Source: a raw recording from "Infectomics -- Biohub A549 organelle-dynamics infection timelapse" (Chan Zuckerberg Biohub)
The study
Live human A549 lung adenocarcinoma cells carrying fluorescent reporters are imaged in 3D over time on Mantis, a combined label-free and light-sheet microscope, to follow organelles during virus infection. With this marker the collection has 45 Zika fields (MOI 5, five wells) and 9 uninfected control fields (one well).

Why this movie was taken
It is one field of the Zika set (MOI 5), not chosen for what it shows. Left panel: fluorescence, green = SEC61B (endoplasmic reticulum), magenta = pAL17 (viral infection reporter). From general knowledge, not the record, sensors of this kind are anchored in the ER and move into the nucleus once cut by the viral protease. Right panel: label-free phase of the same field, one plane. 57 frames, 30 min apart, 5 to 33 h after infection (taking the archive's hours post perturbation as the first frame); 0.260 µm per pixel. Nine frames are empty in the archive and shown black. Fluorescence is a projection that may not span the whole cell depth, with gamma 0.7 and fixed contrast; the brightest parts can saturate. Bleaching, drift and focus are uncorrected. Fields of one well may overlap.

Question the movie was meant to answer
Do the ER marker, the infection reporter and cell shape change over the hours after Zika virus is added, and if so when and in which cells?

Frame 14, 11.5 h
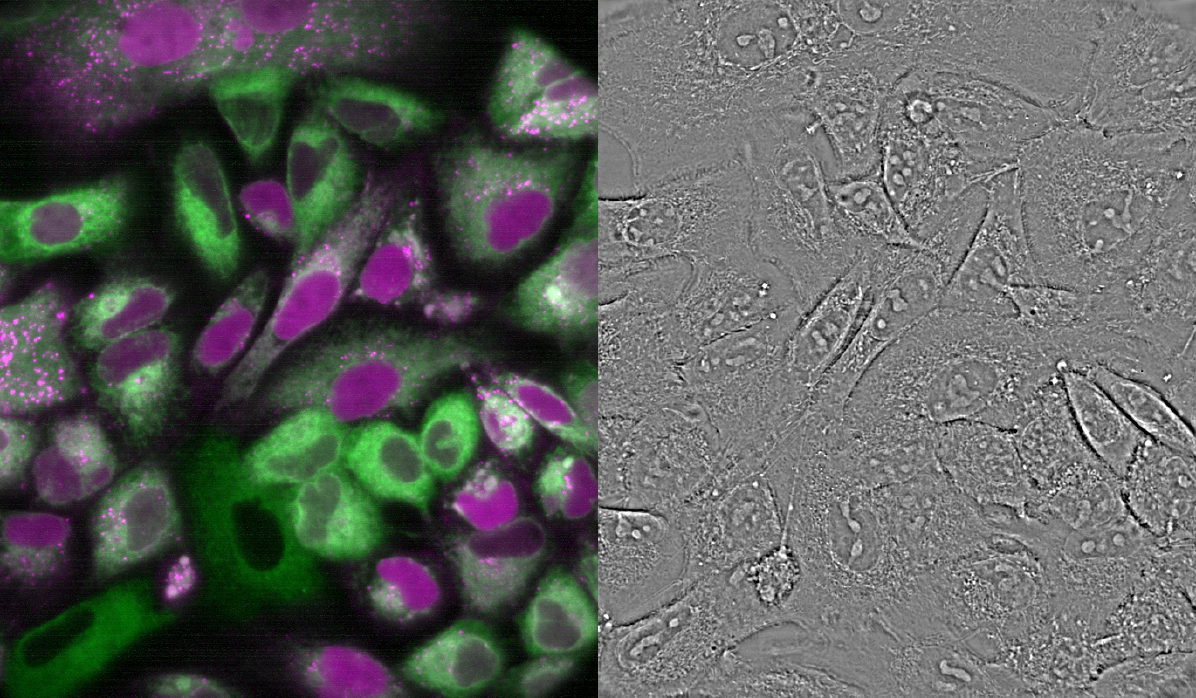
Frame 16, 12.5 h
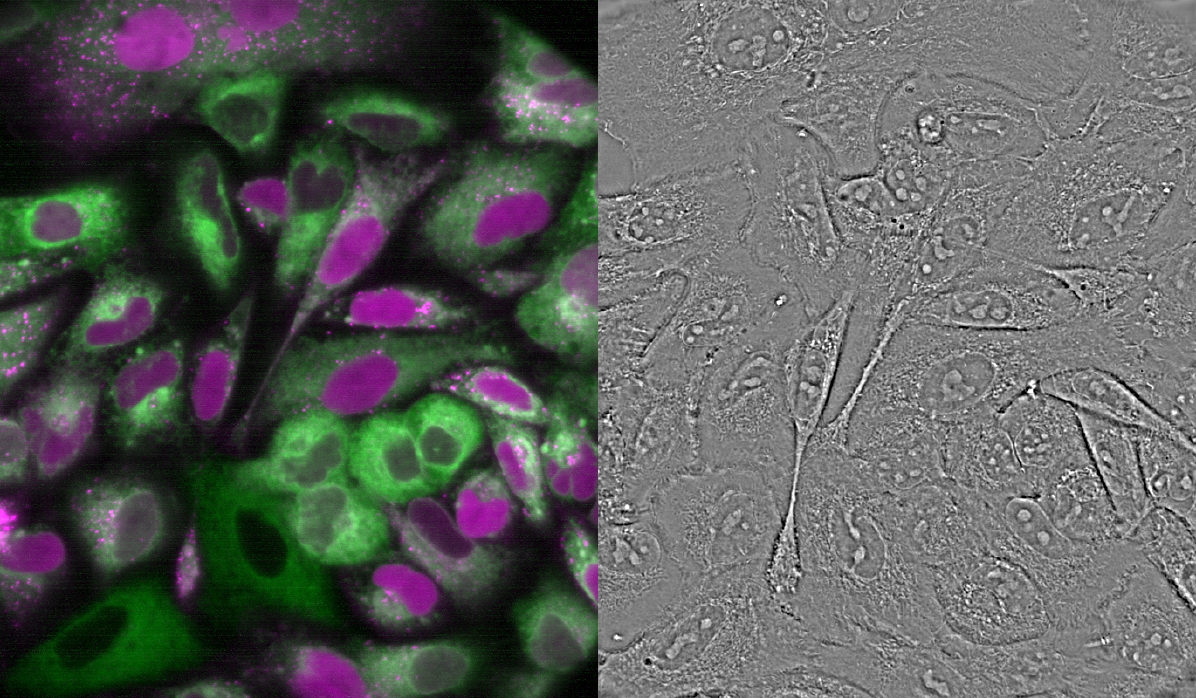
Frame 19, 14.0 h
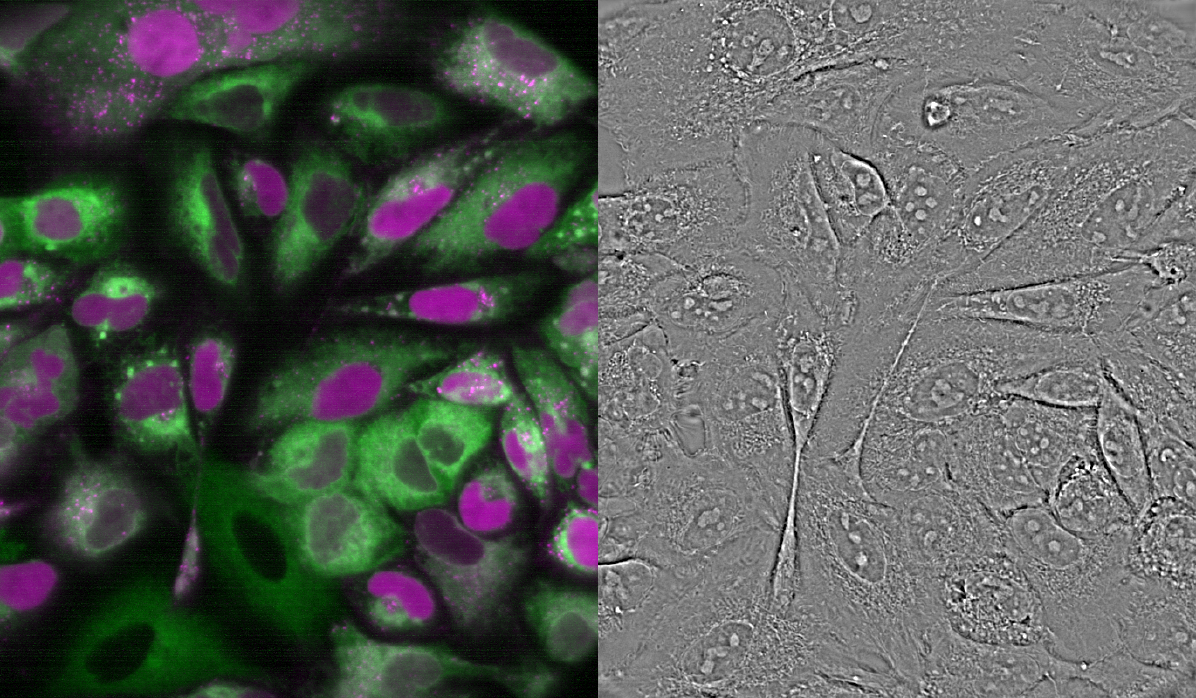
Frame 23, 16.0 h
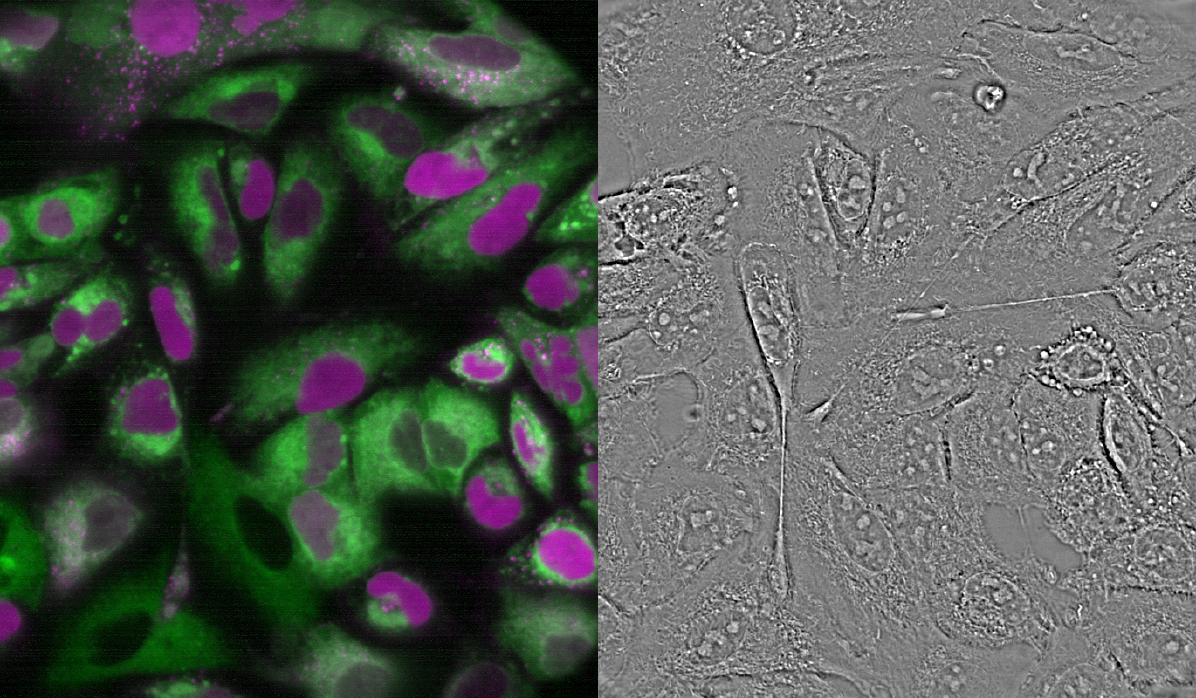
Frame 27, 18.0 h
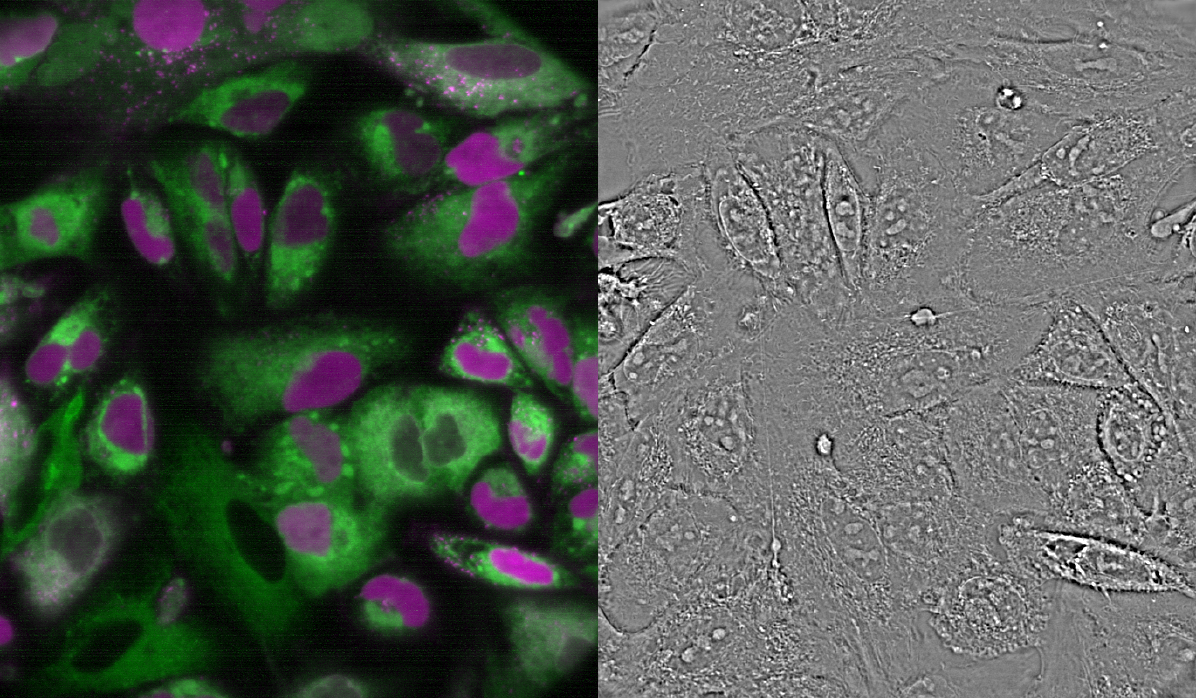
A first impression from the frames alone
Division stops when nuclear pAL17 begins to rise. Seen: at least seven divisions can be followed between 5 and 11 h, and no convincing one afterwards, although open substrate increases late. According to the summary, an uninfected field still had round mitotic cells later. Inference: infection may block entry into mitosis, and the timing around 11 h would place the block close to the first protease activity, well before ER globules or death. Alternatives are light dose, a partly synchronised starting population or small numbers.

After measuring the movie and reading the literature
Zika reporter switching does not strictly stop division
In one field of Zika-exposed lung cells no division was seen after about 11 hours, but five were seen later in two other Zika wells, and at least one cell whose infection reporter had clearly switched on went on to divide into two, so the switch is not a strict stop.

Not tested: mitoses per cell-hour, density-matched fields, and division aligned to each cell's own conversion. No cause is therefore shown.

The observation holds for this field. Seven divisions are seen between 6.5 and 11 h and none in the following 44 frames. The count is by eye and unblinded. Image contrast is stable and only frame 9 is black.

Uninfected fields keep dividing: at least seven divisions after 11.5 h in A2_fov6 and about ten in A2_fov3. Both are from one well, and A2_fov6 has its own sparse stretch at about 13.5-21.5 h. Two other Zika fields also divide after 11.5 h, four times in A4 and once in B3. A complete stop is thus seen in one of three Zika fields. Cell numbers and crowding differ, so these counts suggest, but do not establish, a lower rate with infection.

The proposed block at protease activation is not supported. Six dividers in A4 and B3 were read before division. Three exceed the three control nuclei (red/green 2.2-2.9): B3 at 11.0 h (3.4-6.3), B3 at 20.5 h (6.7-7.9) and A4 at 20 h (5.9-11.4). Three do not: A4 at 13.5 h (2.5-2.6), 24 h (1.6-2.2) and 27 h (0.08). The firmest is B3 at 11.0 h, with bright nuclear reporter before division and in both daughters. The other two are weaker: the B3 20.5 h cell has absolute red of 58-71, no higher than controls (29-93), and the A4 20 h cell has one faint daughter. The A4 24 h cell carries ER globules and its daughters later reach ratios of 7-8, but before division its ratio is not above control.

In the main field four of five dividers read were low in conversion (0.26-0.86), and the fifth (2.96) sat at the control edge. Cells of low conversion stop there too, so conversion alone does not explain the stop.

The fluorescence is a projection: overlapping cytoplasm or nuclei and saturation can distort nuclear ratios, and could mimic the nuclear split at 17-18 h. Phase is one plane, so rounded cells can leave focus; 30 min sampling, the black frame and the field edge can hide events. These affect controls too, where late mitoses are found, so they are unlikely to make the whole 22 h gap.

Nearest opened paper: PMC5180086, where Zika-infected neural progenitors divide abnormally and proliferate less. Spindle defects in infected HeLa cells are also published (PMC5303270). What is left as new is small: one firm and two less firm A549 divisions with the reporter already nuclear. The record has no paper.

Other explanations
1. Strict block at first protease activity: about 8%. For: timing in A3. Against: at least 1 firm and 2 less firm converted cells of 6 read dividers divide; in A3, cells that read unconverted also stop.
2. Partial delay of mitotic entry by infection (part of the best explanation, not exclusive): unmeasured, no cell-cycle marker.
3. Crowding as the main cause in A3: about 17%. For: A3 starts dense, A4 and B3 have open space. Against: dense control A2_fov3 divides to about 32 h; A3 gains open space late without division.
4. Small numbers or partial synchrony as the main cause: about 15%. For: control A2_fov6 has a sparse stretch at about 13.5-21.5 h. Against: 22 h without an event in A3.
5. Light dose or missed mitoses as the main cause: about 5%. Against: controls in the same layout and timing divide to the end, and the same reading finds late events; light dose is not stated.

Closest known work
PMC5180086 (opened, passages), the nearest: Zika-infected human neural progenitors, live imaging 24-72 h after infection, at least 500 mitoses per condition, more abnormal mitoses and progeny death, reduced proliferation in the abstract. Same: infected cultures divide, proliferation falls. Differs: neural progenitors, H2B marker, no protease reporter. Left as new: only division of single A549 cells with the protease reporter already nuclear (1 firm, 2 less firm). 
PMC5303270 (opened, passages): Zika and dengue give extra centriolar foci and multipolar, misplaced spindles in HeLa, by immunofluorescence. 
PMC9640912 (opened, passages): dengue protease reporter moving to the nucleus, with ER marker, live in U2OS; passages found give no division result. 
PMC9555206 (not opened, abstract): Zika inhibits proliferation of neural progenitors. 
PMC13288479 (not opened, abstract): Zika aggresomes in A549 and neural progenitors; no division result in the abstract.

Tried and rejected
Automated round-cell detector (the first version, a check, returned nothing): finds true mitoses (B3 pair at 11 h, score 71; A2_fov3 at 11 h, 65) but also many dying cells in Zika fields, so its counts were not used. Nuclear segmentation: misses low-contrast nuclei, so no cell numbers. Larger fluorescence sheets of the other movies and the view of B4 could not be shown. 
Limits of a check: each reading moves up to 10 pixels to where red minus green is largest, which favours high values; gamma is undone by assuming power 0.7; the ratio is unstable where green is low (9-19). Control reference is only 3 nuclei (red 93, 61, 29; ratio 2.19, 2.49, 2.94); a fourth fell on near-background (red 5, ratio 0.92). The reading of the A4 24 h cell at 22.5 h (red 114, green 71) may have landed partly on an ER globule. A better reading could not be run: the call limit was reached.

